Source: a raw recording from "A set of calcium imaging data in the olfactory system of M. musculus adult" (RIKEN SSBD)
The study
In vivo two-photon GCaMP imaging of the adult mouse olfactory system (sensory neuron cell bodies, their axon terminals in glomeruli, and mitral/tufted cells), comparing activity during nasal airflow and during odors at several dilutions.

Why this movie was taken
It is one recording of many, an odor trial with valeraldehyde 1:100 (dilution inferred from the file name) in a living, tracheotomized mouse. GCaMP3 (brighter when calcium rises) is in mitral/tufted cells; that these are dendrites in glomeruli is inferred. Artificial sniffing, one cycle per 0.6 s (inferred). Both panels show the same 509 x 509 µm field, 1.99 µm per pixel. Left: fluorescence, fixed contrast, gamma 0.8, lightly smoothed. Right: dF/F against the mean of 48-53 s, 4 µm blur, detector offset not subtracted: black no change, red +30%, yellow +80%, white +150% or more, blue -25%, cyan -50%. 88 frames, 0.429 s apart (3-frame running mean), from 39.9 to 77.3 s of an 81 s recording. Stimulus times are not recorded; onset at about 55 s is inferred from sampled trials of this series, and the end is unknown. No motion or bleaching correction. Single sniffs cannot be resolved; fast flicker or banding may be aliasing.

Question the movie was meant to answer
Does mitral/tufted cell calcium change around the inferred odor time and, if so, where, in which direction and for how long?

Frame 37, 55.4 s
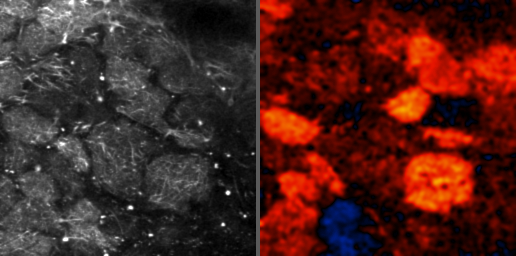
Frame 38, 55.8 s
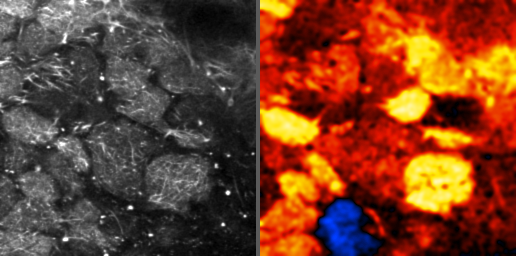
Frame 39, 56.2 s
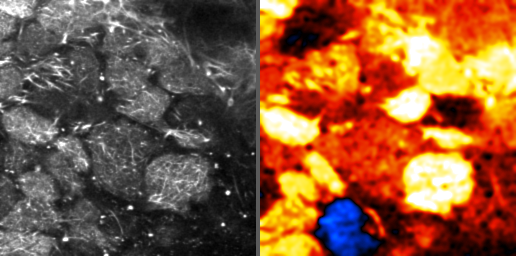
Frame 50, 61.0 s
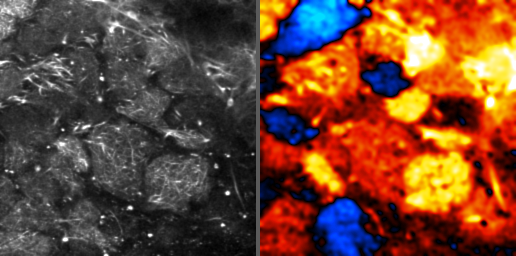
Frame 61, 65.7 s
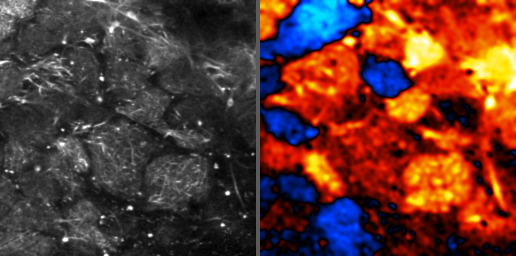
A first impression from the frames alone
One of the strongest responders inverts from strong excitation to suppression while the odor response continues elsewhere. Frames: the tuft rises with the first responders, reaches about 120-130% by 56.2-57 s, falls to about 30% by 58.8 s and is about -10% by 61.0 s. It stays low past the fast fall at 67-68 s and returns to about baseline only near 71.7-72.1 s. The right-central tuft had a similar early peak but stays clearly raised until about 66.6 s, so a common fall in odor cannot explain the inversion. Known: strongly driven sensory axons can adapt or enter depolarization block, and periglomerular GABA can reduce their release. Inference: a very high-affinity input may silence itself, removing its sniff-driven baseline as well. Slow recovery after the probable offset fits axon fatigue better than inhibition that follows the odor.

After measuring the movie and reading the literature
One smell-processing unit fires, then goes quiet early
In one recording of a long smell, a strongly excited cluster of nerve endings in a mouse's olfactory bulb went quiet within about five seconds and fell below its resting level while many neighbours stayed active; in two other recordings it also faded early, but later and without a clear drop below rest during the smell.

Whether sensory axons or bulb inhibition silence this glomerulus cannot be tested here: only M/T calcium was recorded, without drugs, dilutions or a blank. What is seen is narrower. During the inferred valeraldehyde presentation, the left-edge glomerulus rises with the first responders to at least 138%, is at 32% by 58.8 s, crosses zero near 59.7 s and averages -13% at 63-67 s, while an equally strong right-central tuft stays doubled. The early collapse repeats in 3 of 3 movies of the same field; clear inversion before the field-wide fall occurs in 1 of 3 (-13, -4.5, +2%). It is not unique: 2 of 7 strongly excited regions invert in the main movie.

Motion is below 0.3 pixel and the surround brightens. Fine structure around the target is kept, although contrast inside it drops during the dip and later returns. Pre-odor averages wander to -6%, so the main dip is real beyond that, but its exact depth is not secure. The running mean cannot make a dip lasting seconds.

The collapse comes later from file 7 to 9: response width grows in 6 of 6 target tiles and 4 of 4 tiles of a neighbouring glomerulus. But it also grows in 26 of 51 other fast-decaying tiles, if by less (0.96 against 1.67 s), so part is shared across the field. Target peak does not decline in order (0 of 6 tiles), and among the 48 strongest tiles only 2 invert. These results count against simple self-silencing by strong drive.

Reduced sensory input (about 42%) and circuit inhibition (about 40%) are nearly even. Published glutamate imaging ties stronger adaptation to concentration and M/T suppression to reduced glutamate, but found suppressive calcium very rare in glomeruli with excitatory glutamate (PMC8059884). Blocking ionotropic glutamate receptors reduced adaptation and removed suppressive M/T responses, whereas GABA-B block did not (PMC8578712). The first reader's recovery argument fails, since a low at 68-70.5 s follows in 3 of 3 movies, including the one without earlier inversion.

The source paper was not available. Adapting and biphasic M/T glomeruli are established, PMC8059884 being nearest. What remains is a modest lead: shut-off time can shift by seconds between nominally identical trials in one field. It needs known trial order, a dilution series, and axon or glutamate imaging.

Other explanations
1. Circuit inhibition overtaking excitation, within or between glomeruli, about 40%. For: at least three nearby regions are suppressed during the odor; blocking ionotropic glutamate receptors reduced adaptation in many pairs and eliminated suppressive M/T calcium responses in the example map (PMC8578712); inhibition between glomeruli models non-monotonic output (PMC11908152). Against, weakly: bottom and centre suppressed regions keep similar timing across files (centre zero 59.4, 59.6, 60.1 s; bottom about -25 to -30%) while the target moves. Weaker drive would also recruit less local inhibition, so the shift does not separate this from the preferred account. The GABA-B presynaptic form is disfavoured because suppression persisted under a GABA-B blocker.

2. Depolarization block of M/T cells, about 6%. Follows a large peak, but block should first leave calcium high; not testable at 0.43 s.

3. Cortical or other delayed feedback, about 6%. Proposed source of adaptation (PMC5719977); no test here.

4. Artefact, about 6%: focus, bleaching, baseline wander, display scaling. Cannot easily explain a collapse in 3 of 3, but baseline wander reaches -6% and contrast within the target falls during the dip, so the below-baseline part is less secure than the collapse.

The first reader's point that slow recovery favours axon fatigue fails: the low at 68-70.5 s occurs in 3 of 3 movies, including the one without earlier inversion, and a low near 70 s is seen in other glomeruli.

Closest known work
Nearest: PMC8059884 (opened), glutamate and calcium imaging of mouse M/T tufts. Same: adapting and biphasic responses (biphasic glutamate in 26 of 748 pairs), more adaptation at higher concentration, suppression usually with reduced glutamate. Differs: 3-4 s odors and averaged trials; suppressive calcium very rare where glutamate was excitatory (2 of 72). Left as new: only the trial-to-trial shift in shut-off time during a longer odor, in one field.
PMC8578712 (opened): ionotropic block reduced adaptation; GABA-B block spared suppression.
PMC11908152 (opened): nearly half of M/T glomeruli rise then fall across concentrations, more in sensitive ones; it says this is not rapid adaptation within the stimulus.
PMC5719977 (opened): mitral cells adapt to about half of peak by 15 s; cell bodies.
PMC4585128 (opened): M/T glomerular habituation attributed to sensory neurons; wide field, 30 s odor.
PMC7198493 (opened): neurons lacking OMP fall silent from depolarization; heterozygous ones mainly adapt.
PMC12236928 (opened): early glomeruli suppress later-activated ones on a sub-second scale.
Lecoq 2009 on peripheral adaptation: seen only as a citation, not opened.

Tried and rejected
Lateral drift, saturation and light spill as the cause: rejected. Focus change: unlikely around the target, not excluded within it. Bright-spot constancy as a focus test: median change 0.1%, but the 10th-90th percentiles run from -28% to +38%, so uninformative.
My earlier claim that the delay is specific to this glomerulus: narrowed, 26 of 51 other fast tiles also widen in order. My earlier claim that weakening drive supports input adaptation: weakened, target peak does not fall (0 of 6 tiles).
Strength alone predicts inversion: rejected (2 of 48). Uniqueness: rejected (2 of 7 strong regions). Slow recovery as a sign of axon fatigue: rejected.
Processing: the 3-frame mean (1.3 s) blurs onset and crossings but cannot create a multi-second dip; dF/F against one baseline can shift the level by several percent; display clipping hides the true panel peak; files cover 39.9-77.3 s only, so later recovery is unseen.

